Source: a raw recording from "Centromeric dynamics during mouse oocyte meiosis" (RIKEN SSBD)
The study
The deposit holds confocal time-lapses of mouse oocytes in meiosis, on SUMO, PIAS ligases, Sgo2 and PP2A at centromeres, and on centromeric cohesion. Related recordings use CENP-C fused to PIAS1, or to its dominant-negative C350S form, in Sgo2+/+ or Sgo2-/- oocytes.

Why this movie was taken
It is one recording of many. This oocyte is Sgo2+/+ and expresses mNeonGreen-CENP-C without PIAS1, so it is probably a comparison for the PIAS1 fusions. It is one of two recordings in its session, probably consecutive parts; this part has only 3 frames, about 1.8 min apart, from 0 to 3.595 min. The stage at the first frame is not recorded. Left: maximum projection of 21 planes 1.2 µm apart, so depth is lost and signals may overlap; green is the CENP-C fusion (kinetochores), magenta is H2B-mCherry (chromosomes). Right: transmitted light, middle plane only. Field 30 µm, 0.068 µm per pixel. Smoothed, gamma 0.8, fixed contrast per channel, bleaching uncorrected. Jumps of the whole field are probably the microscope re-centring on the chromosomes. No stimulus or treatment is stated.

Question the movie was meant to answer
How are the chromosomes and the kinetochore signals arranged in this oocyte, and does anything change over these few minutes?

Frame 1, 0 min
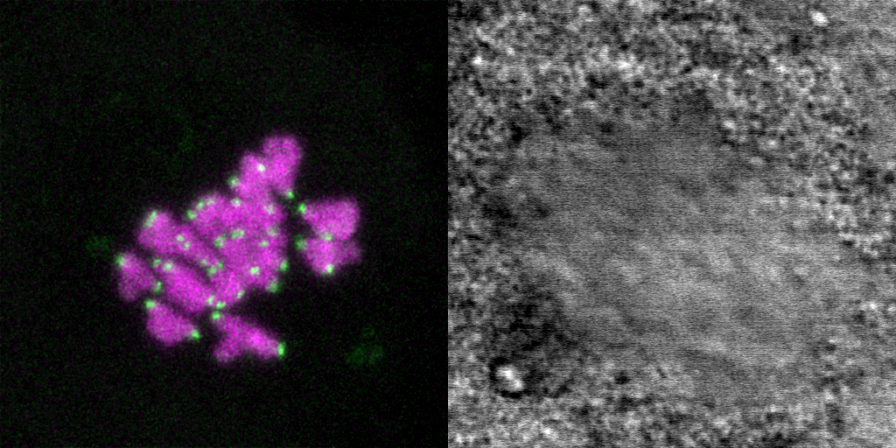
This mouse oocyte is positioning its paired chromosomes for the first meiotic division, and the clearest shapes suggest late prometaphase or early metaphase I. At that stage, 20 bivalents, each made of two homologues joined through crossovers and arm cohesion, are pulled toward opposite spindle poles. Mouse centromeres lie near chromosome ends, so a stretched bivalent carries its kinetochores at its two tips. Several H2B-labelled bodies show this, with CENP-C, an inner-kinetochore protein, at both ends. About 39 CENP-C foci can be told apart, close to the 40 expected if each homologue's sister kinetochores are fused into one unit, as is usual in mouse meiosis I (PMC4823989). A few foci look double; these could be resolved sisters or kinetochores of different bivalents overlapping in depth.

Many bivalents lie side by side with their long axes roughly parallel, forming a broad, loose band across that axis, as if most are already bioriented. Two bodies lie beside one face of the band, parted from each other by a cleft, and another bivalent lies below that face, so alignment looks incomplete, although the projection hides depth. The granule-poor cytoplasm around them is probably the spindle region excluding organelles; microtubules are not labelled.

From other work, Sgo2 recruits PP2A to protect centromeric cohesin from separase (PMC5612927), keeping sister chromatids together after homologues part at anaphase I. This oocyte has Sgo2 and no PIAS1 fusion, so it probably shows the baseline arrangement. Neither Sgo2 nor cohesin is visible here, and no homologue separation is evident.

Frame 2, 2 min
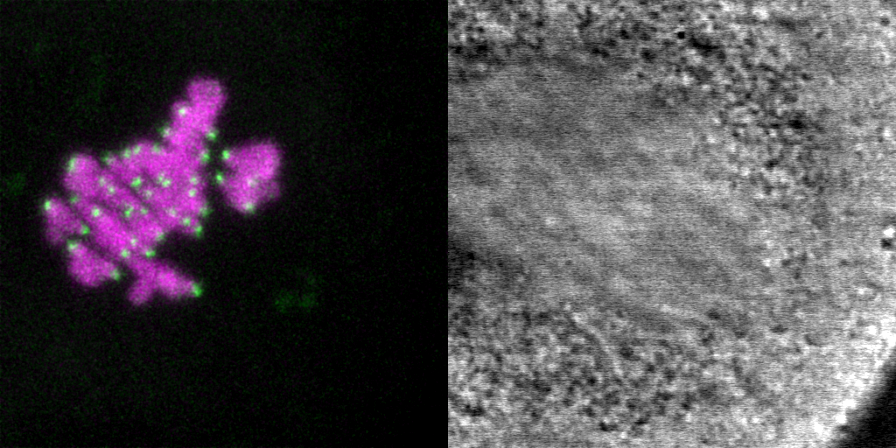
The bivalents keep their paired arrangement, with CENP-C still at the two ends of the clearest ones, which fits continued biorientation; tension itself is not measured. Chromosomes, faint cytoplasmic CENP-C patches and granule-poor zone shift together by about 6.5 µm, so most displacement belongs to the whole field or cell, not to chromosome travel. Relative to the group, the outlying bivalent at its lower edge has come about half a micrometre closer and now touches or overlaps the band. The two side bodies nearly close the cleft between them: their inner CENP-C signals draw together by roughly 0.8 µm, from 2.4 to 1.6 µm, mostly because the lower body moves, but they stay apart from the main band. Spindle forces may be adjusting these bivalents, or they may have tilted slightly in projection.

Most other CENP-C foci shift by only about 0.3 µm relative to the group, in no common direction, as expected for bivalents held between two poles and jostling. The streaks in the clear cytoplasm run within about 15 degrees of the bivalent axes, but the granular cytoplasm has the same grain, so they are weak evidence for the spindle's direction. The homologues remain joined, so separase has probably not yet cut arm cohesin.

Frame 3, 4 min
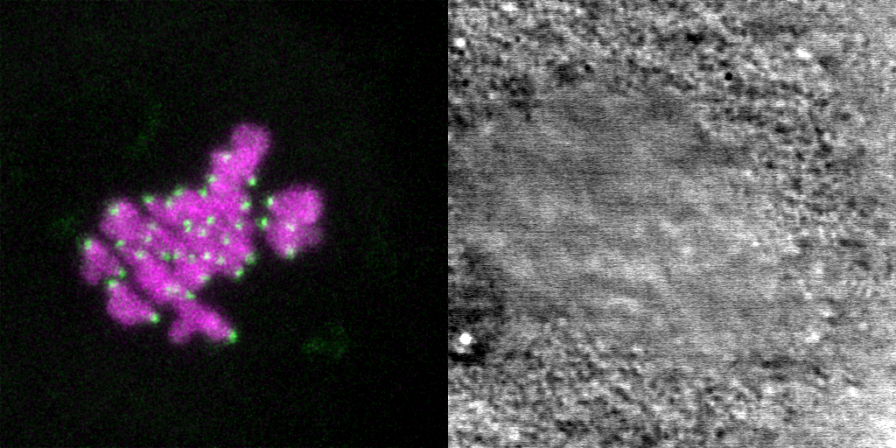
The oocyte still holds its homologues together, so the recording ends before anaphase I. Chromosomes, faint cytoplasmic CENP-C patches and the granule-poor zone again move mostly as one, about 4 µm, which is field or whole-cell displacement. Against that shared shift, the lower outlying bivalent edges further toward the band, its free kinetochore moving about 0.4 µm. The two side bodies have almost stopped approaching each other: their facing CENP-C signals are only about 0.15 µm closer, at 1.5 µm, and the bodies' centre stays about 7.5 µm from the band's. Faint H2B signal now partly fills the slit between these bodies and the band, perhaps a chromosome arm or part of a bivalent at another depth. Alignment still looks incomplete in projection.

CENP-C signals shift by about 0.3 µm on average and by up to about 0.6 µm. One close pair inside the band either merges or moves apart to about 1 µm, while another signal becomes a clearer doublet. This makes it unsafe to read doublets as resolved sister kinetochores: slight tilting or overlapping depths could create or hide them. The small, uncoordinated shifts fit bivalents jostling under spindle forces, with arm cohesion probably intact. Nothing here tests Sgo2's protective role, which matters once separase acts.

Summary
This mouse oocyte holds its homologues together throughout, most likely in late prometaphase or early metaphase of meiosis I. Crossovers and arm cohesion join each pair into a bivalent, and spindle pull on the kinetochores at its two tips probably stretches it. At 0 min, many H2B-labelled bivalents lie roughly parallel in a loose band, several with CENP-C at both ends, while a few sit apart. A granule-poor zone, probably the spindle, surrounds them. Each frame shows 38 or 39 CENP-C foci, close to the 40 expected if sister kinetochores act as fused pairs.

By 2 min, the lower outlying bivalent touches or overlaps the band, and the two side bodies have nearly closed the cleft between them, their inner kinetochores drawing from 2.4 to 1.6 µm apart. By 4 min, the lower bivalent has moved about 0.4 µm further in, whereas the side bodies have almost stopped approaching each other and stay off the band. The largest displacements, 6.5 and 4 µm, are shared with the surrounding cytoplasm and are not chromosome travel. Homologues do not separate, so separase has probably not yet cut arm cohesin.

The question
The movie answers this partly. All three frames show the arrangement: a band of mostly parallel bivalents, apparently bioriented, with CENP-C at their tips and a few outliers. The changes are small: typical CENP-C foci move about 0.3 µm per interval relative to the group, slightly less than the roughly 0.4 µm typical of meiosis I in two other Sgo2+/+ CENP-C oocytes of this deposit. The changes therefore look like ordinary jostling. One of those oocytes, filmed through anaphase I, drew its homologues far apart within a few minutes; nothing like that occurs here.

The projection prevents a reliable count of bivalents or of separate sister kinetochores, and the stage is inferred from shape. As a single Sgo2+/+ oocyte, it gives a baseline view but cannot show what PIAS1, Sgo2 or PP2A does.

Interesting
1. The two side bodies and the lower bivalent sit off the same face of the band, yet their paired CENP-C signals run roughly parallel to the other bivalents. In another Sgo2+/+ CENP-C oocyte of the deposit, similar outliers persisted for over an hour, and when its chromosomes spread into a wider view they lay at the rim of the group, arms pointing outward. The bodies here may likewise be bioriented rim bivalents of a tilted plate, rather than late aligners. Confidence is low to moderate; three-dimensional tracking with labelled microtubules, continued to anaphase, would test this.

2. The oocyte's probable edge appears at 2 min, about 23 µm from the chromosomes, on the side toward which the bivalent axes roughly point. The spindle may be off-centre, consistent with the migration that precedes anaphase I in other mouse oocytes (PMC6168559). Confidence is low to moderate; whole-oocyte imaging of spindle and actin would show whether it moves.

3. Faint patches in the CENP-C channel persist near the margin of the granule-poor zone. Similar patches occur in two other CENP-C oocytes during meiosis I, and in one of them none was evident in the frames checked after anaphase I. They could be excess fusion protein, autofluorescent organelles or, less likely, material at spindle-organising centres. Confidence is low; uninjected controls, lower expression, and pericentrin and membrane markers would separate these.

